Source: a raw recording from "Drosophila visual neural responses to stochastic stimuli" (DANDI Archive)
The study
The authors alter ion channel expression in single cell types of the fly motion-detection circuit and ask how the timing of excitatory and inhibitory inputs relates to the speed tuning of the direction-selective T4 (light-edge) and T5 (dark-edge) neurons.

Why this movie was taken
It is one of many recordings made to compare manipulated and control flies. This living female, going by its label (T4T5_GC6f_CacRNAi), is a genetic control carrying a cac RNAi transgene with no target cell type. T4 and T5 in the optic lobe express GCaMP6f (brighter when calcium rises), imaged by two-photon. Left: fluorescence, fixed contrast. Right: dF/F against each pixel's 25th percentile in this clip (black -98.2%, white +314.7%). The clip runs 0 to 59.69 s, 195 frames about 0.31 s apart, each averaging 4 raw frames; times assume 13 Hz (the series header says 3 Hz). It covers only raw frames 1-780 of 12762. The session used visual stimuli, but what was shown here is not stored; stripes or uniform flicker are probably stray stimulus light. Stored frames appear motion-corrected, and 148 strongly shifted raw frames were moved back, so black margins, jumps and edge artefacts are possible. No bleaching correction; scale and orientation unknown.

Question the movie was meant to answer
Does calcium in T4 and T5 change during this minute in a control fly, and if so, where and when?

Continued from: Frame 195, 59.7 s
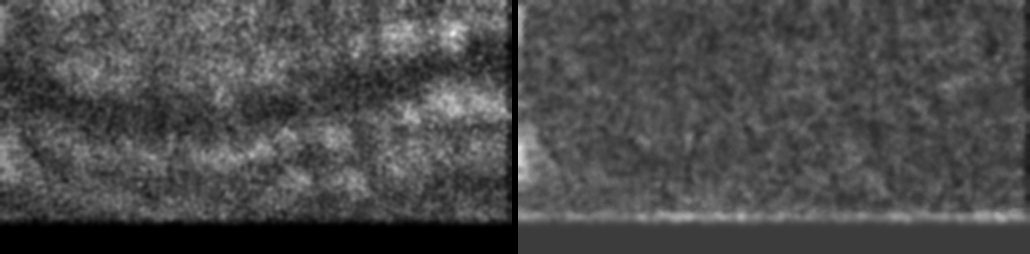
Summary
T4 and T5 compare inputs arriving with different delays from neighbouring points in space. From other work, motion in a preferred direction depolarises them, calcium enters, and their axons signal in the lobula plate; T4 answers brightness increments and T5 decrements (PMC5582866). With no target cell for the cacophony RNAi, this circuit should behave normally.

Over this minute, the neurons mostly stayed near resting calcium, interrupted by local events. The gap-facing border of the broad territory, then neurites beyond the curved layer, brightened at 8.6-10.2 s. From 11.1 to 13.2 s a patch swept along the outer margin by about a third of the imaged width, while several aligned layers at the opposite end were intense at 12.0-12.9 s. A few neurites beyond the curved layer were active from 33.8 to 36.0 s. The longest event, 37.5-41.8 s, spanned several layers. The curved layer's bright end rose at 27.1-27.7 s and again at 50.2-52.9 s. Weaker rises came at 24.3 and 48.3 s, and clear ones at 57.8-59.1 s, followed by the lateral edge at 59.7 s. Strong, layer-wide dF/F bands, as at 3.1, 28.3 and 53.2 s, were brain movement.

The whole field also brightened and dimmed, gap and arbors equally: up from about 8, 33 and 57 s, down from about 21.5 and 46.5 s. This is most simply stray stimulus light, and three other flies of the dataset show nearly the same time course.

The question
Yes, calcium changed, in local groups lasting from under 1 s to over 4 s, with no convincing layer-wide response. The best evidence is at 9.2-9.8, 27.1-27.7, 33.8-36.0, 37.5-41.5, 50.5-52.6 and 57.8-58.8 s, when neurites brightened while their layers held position. The sites were the broad territory's gap-facing border, the curved layer, the neurites beyond it and the outer margin. At 12.0-12.9 s activity was strong, but clipping and missing data make its size uncertain.

Events came while stray light changed or within about 4 s afterwards, and the cells were quiet during steady light and steady dark. In two of the other flies, including one control, local activity clustered at similar times. So visual stimulation probably drove much of this activity, perhaps as light and dark edges crossing the display, though the stimulus itself is not stored. Layer identity and T4 versus T5 cannot be settled. One fly and part of one recording cannot show what is typical of controls.

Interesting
1. Activity travelled along the outer margin at 11.1-13.2 s, and the order centre then lateral edge recurred about 49 s later. This looks like a retinotopic sweep repeated with the stimulus. I am fairly confident of the sweep, less of its cause. Aligning responses to logged edge position, with both directions shown, would test it.

2. Neurites on opposite sides of the gap rose together at 9.5, 37.5 and 57.8 s, and a thin process crossed the gap at 37.8-40.3 s. They may be parts of the same cells, or cells sharing a retinotopic position. The co-activity is fairly certain, the continuity is not. Sparse labelling of single T4 or T5 cells with volumetric imaging would test this.

3. The broad territory's border spot stayed intense for about 2.5 s and its neighbour raised for over 3 s, while patches in and beyond the curved layer faded sooner. Calcium entry or clearance may differ between compartments. I am moderately unsure, because missing data and focus changes interfere. Repeated trials with a calcium-insensitive red marker, and a faster indicator, would help.

4. The large displacements at 3.1, 28.0 and 53.2 s came about 25 s apart, close to the interval between successive brightenings, and the last two followed rises at the curved layer's bright end. The fly may move in answer to the stimulus, but other shifts do not fit this pattern. Confidence is low. Filming the legs with logged stimuli would test it.

